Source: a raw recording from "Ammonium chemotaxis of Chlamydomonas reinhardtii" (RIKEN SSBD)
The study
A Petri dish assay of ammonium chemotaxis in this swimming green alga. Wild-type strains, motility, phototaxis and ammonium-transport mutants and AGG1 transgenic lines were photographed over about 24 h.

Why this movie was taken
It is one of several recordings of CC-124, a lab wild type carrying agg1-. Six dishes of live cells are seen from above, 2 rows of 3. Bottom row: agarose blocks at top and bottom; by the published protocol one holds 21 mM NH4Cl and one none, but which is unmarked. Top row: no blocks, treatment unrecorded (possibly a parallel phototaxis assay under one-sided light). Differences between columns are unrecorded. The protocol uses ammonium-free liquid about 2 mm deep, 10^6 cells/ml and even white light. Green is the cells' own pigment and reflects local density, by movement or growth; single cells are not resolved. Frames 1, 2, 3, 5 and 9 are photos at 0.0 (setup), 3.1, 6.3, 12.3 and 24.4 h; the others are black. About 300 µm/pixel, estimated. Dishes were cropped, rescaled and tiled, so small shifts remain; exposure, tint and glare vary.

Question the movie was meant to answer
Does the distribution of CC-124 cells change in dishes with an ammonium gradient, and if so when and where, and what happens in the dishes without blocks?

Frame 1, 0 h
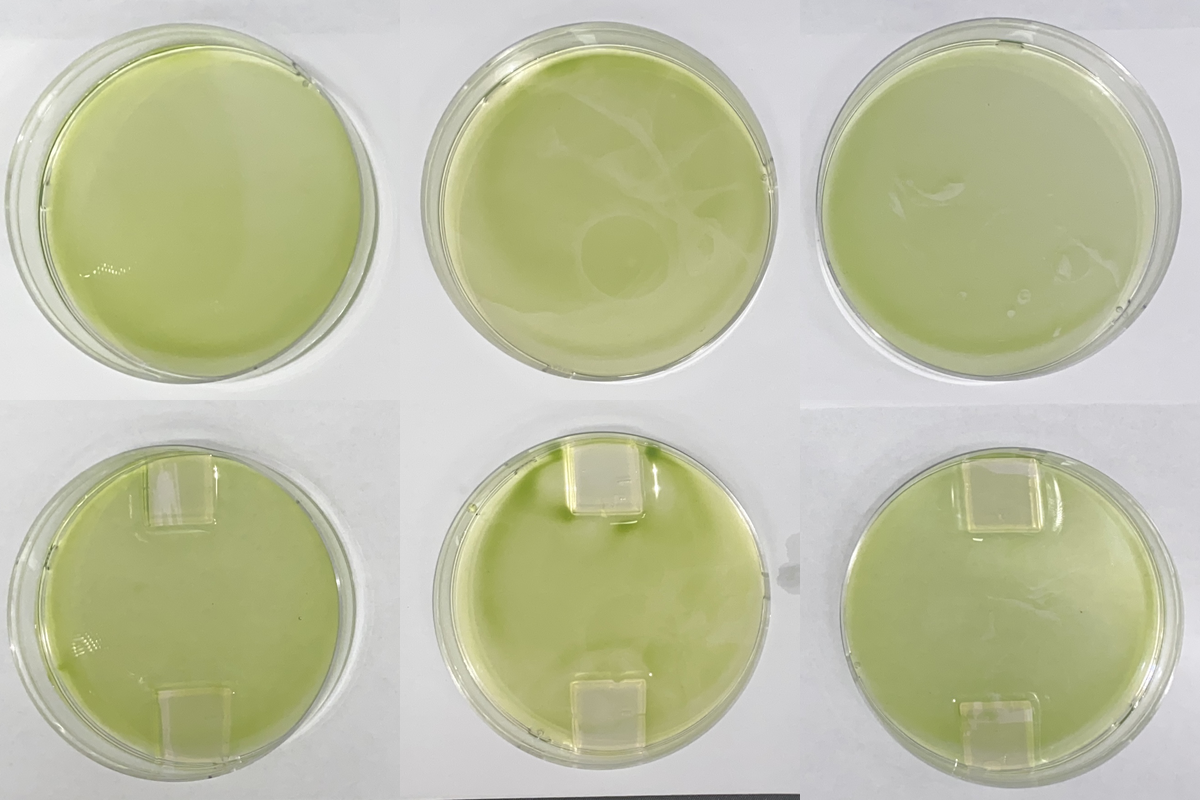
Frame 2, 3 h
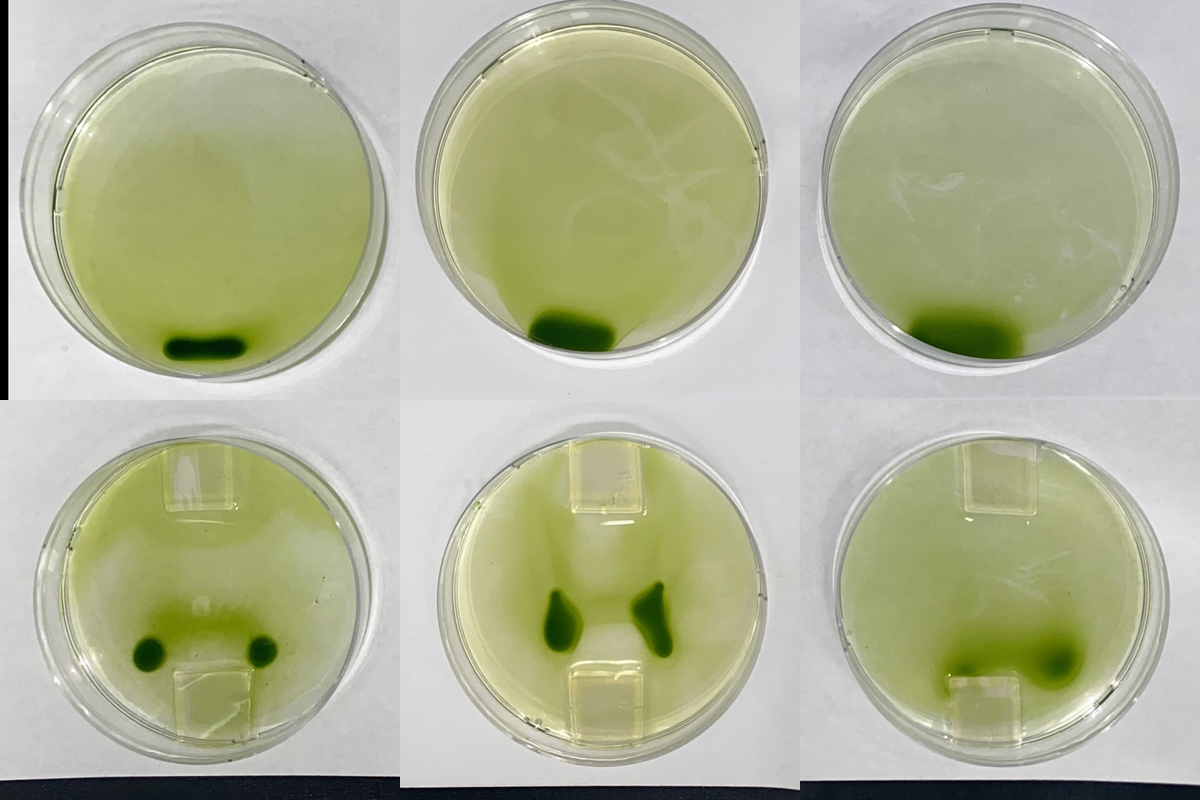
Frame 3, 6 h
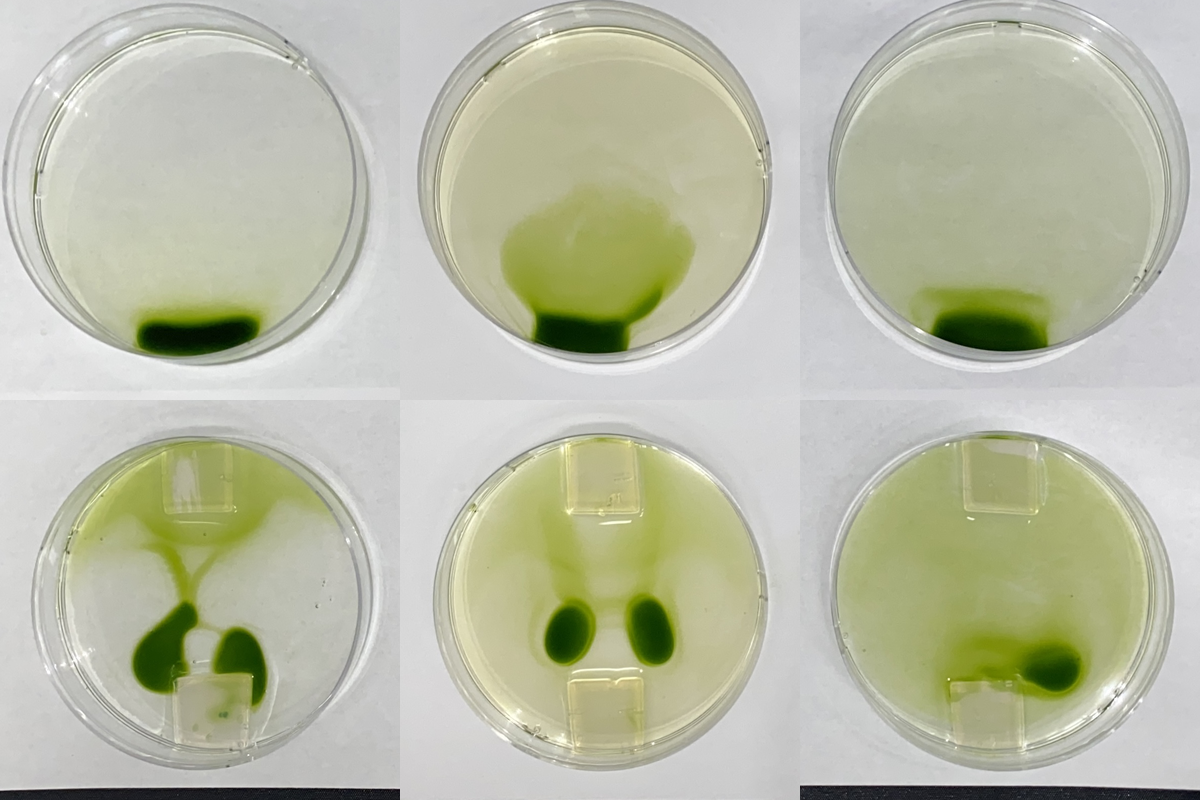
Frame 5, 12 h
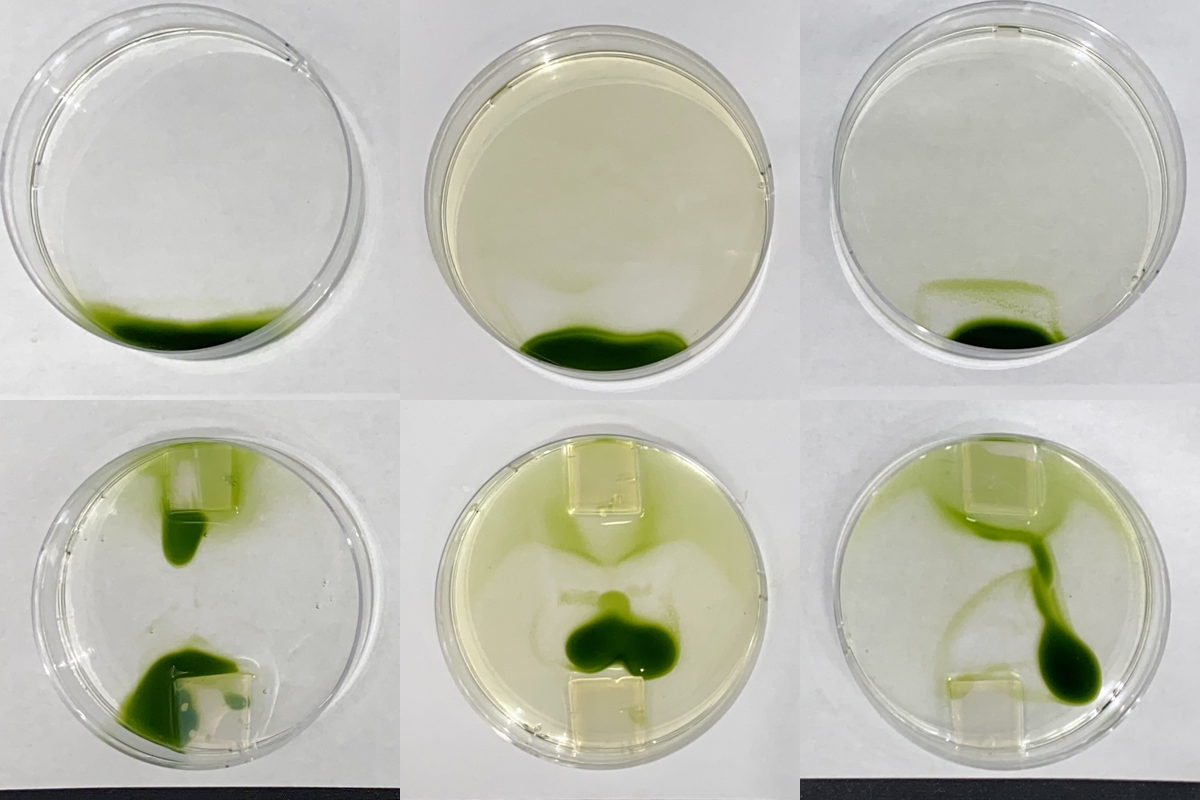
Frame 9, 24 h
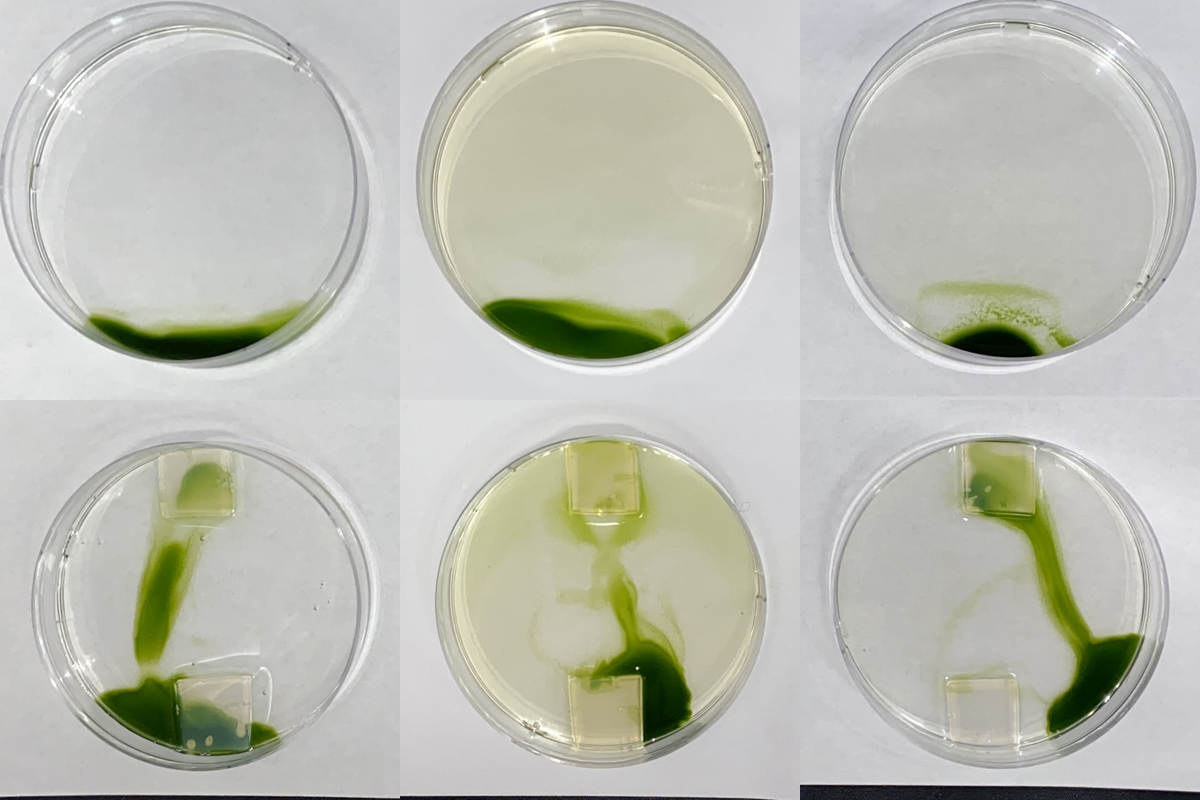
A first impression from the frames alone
Paired masses are unstable: each dish breaks left-right symmetry and ends dominated by one side, and the side varies. Seen: at 3 h the left and middle dishes hold a near mirror-image pair of masses off the lower block's corners, and the right dish holds an unequal pair. By 6 h the left pair is unequal and one mass dominates in the right dish. By 12 h the left and middle pairs have fused. By 24 h most cells lie on one side of the block: its left in the left dish, its right in the middle and right dishes. Inference: a fixed cue (light direction, block chemistry) can set up the symmetric pair but does not easily explain late loss of symmetry with a variable side. Self-reinforcing gathering would explain it, for example denser masses drawing stronger inflow, shading themselves more, or cells following a local flow. This would be coarsening of two competing masses, a collective behaviour separate from the response to ammonium. Small asymmetries in block placement or light could also pick the side.

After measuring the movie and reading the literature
Algal masses merge; lopsided ending not general
In nine of nine dishes over three movies, swimming algae between two agarose blocks ended mostly in one dense mass, but only four of nine ended strongly on one side, and what picks the side was not established.

What picks the side could not be tested: nothing here varies block placement, light or density, and the one association I found with block offset did not hold up. What can be said is descriptive.

In an ammonium gradient, CC-124 cells collect within hours into dense masses, often a pair flanking the axis between the blocks. The first reader noted that in this movie these end lopsided, on a variable side, and suggested competition between self-reinforcing masses.

The endings are real. All three main dishes finish strongly one-sided: -0.72, +1.00 and +1.00, at every threshold and axis position tried. But the right dish was lopsided by 3 h, so only two lose symmetry, and the left dish's mass also extends under the block.

The replicates narrow the claim. Early masses become mostly one in nine of nine dishes. A strongly one-sided ending appears in four of nine: three here and one of six elsewhere. On 9_24 the masses wrap around the block at -0.02, -0.18 and +0.24.

Evidence on competition is mixed. For it: imbalance is larger at the end than early in six of nine dishes, widens between the second and third photos in three of five dishes with two masses (all three in this movie), and the small mass in the main right dish disappears. In the 9_24 right dish the density-weighted index also rises throughout (+0.03 to +0.31). Against it: both masses grow in four of those five dishes before fusion, imbalance narrows in two of five, and one equally balanced pair stays near balance for 25 h.

Evidence on a fixed cue is also weak. Early and final sides agree in five of six dishes of two dates but only five of nine overall. The early excess lay opposite the set-up block offset in six dishes (rho -0.94, p 0.017), but with 3-h offsets it is -0.75 (p 0.11), over nine dishes -0.42 (p 0.26), and one early value depends on threshold. Many correlations were tried. Light may matter, since the authors report strong sensitivity to light gradients, but it was not measured and column effects are not significant.

The nearest paper, Nelson et al. 2023, already reports aggregation and collective migration in this assay, following position along the gradient only. Merging of aggregates is known in Enterobacter and gathering of convection spots in Euglena. What remains new is small: counts of fusion and of one-sided endings.

Tiling and small shifts cannot make the strong endings, but five photos can hide what happens between them, and saturation means area is not cell number. Five-minute time-lapse with centred and offset blocks, measured light and rotated dishes would decide.

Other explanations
1) Self-reinforcing competition with random winner, about 20%. FOR: |AI| rises from early to final in 6 of 9 dishes; main middle goes from +0.05 at 6 h to +1.00 at 24 h; in 3 of 5 dishes with two masses at the early photo imbalance widens by the next (all three main dishes); main right's small mass vanishes (54 to 0 px); three 9_27 signs flip. In 9_24 right the density-weighted index rises steadily (+0.03, +0.06, +0.24, +0.31) though area AI goes 0.68, 0.41, 0.50, 0.24. AGAINST: both masses grow in 4 of those 5 dishes before fusion; imbalance narrows in 2 of 5; |AI| falls in 3 of 9; 9_24 left and middle end near balance.
2) Uneven light on negatively phototactic CC-124 alone, about 20%. FOR: the paper reports strong bias by any light gradient; right-column dishes end right-heavy 3 of 3. AGAINST: column effect p 0.30 early, 0.16 final; light unmeasured.
3) Buoyancy-driven convection, about 10%. FOR: lateral accumulation of Chlamydomonas drives convection (PMC13014229). AGAINST: no flow visible.
4) Handling or block movement at photos, about 10%; cannot be excluded: block offset from the dish centre differs between set-up and 3 h by up to several px.
5) Crop, tiling or axis artefact for the strong endings: rejected by the +/-8 px and threshold tests.

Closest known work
PMC10319813 (opened): nearest; same assay and strain, aggregation then collective migration. Left as new: only a count of fusion (9 of 9) and of one-sided endings (4 of 9). PMC8759663 (passages opened): Enterobacter aggregates migrate and merge by unbalanced boundary fluxes and density-dependent motility loss; differs in organism, many clusters, no ammonium source; leaves open whether symmetry breaking is random or environmental. PMC10063821 (passages opened): Euglena convection spots gather into one localized pattern under even light from below; minutes, no chemical gradient. PMC13014229 (passages opened): light-made dense Chlamydomonas regions drive convection rolls; not two-mass fusion. PMC11621555 (passages opened): ammonium chemotaxis mutants; nothing found on paired masses.

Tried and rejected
Block offset as predictor of side: suggestive with set-up offsets only, not robust to 3-h offsets, nine dishes or reading error; not kept as a finding. Early AI as predictor of final AI: 0.75 (p 0.11) six dishes, 0.27 (p 0.49) nine; sign 5 of 9. Column match of aligned density maps, 9_20 against 9_24: whole maps best of 6 assignments at 5-6, 12-14 and 24 h and second at 3 h, but antisymmetric part only 3rd, 4th, 5th and 5th; pairs with 9_27 give no consistent match. Column effect on AI not significant. Bounding-box centres replaced by circle fits, which fail where cells have left part of the dish. No-block dishes not used as light control because they may have been under a one-sided cover. The photos are sparse excerpts: splitting and re-fusing between them could be missed, and saturation hides mass within dense areas.

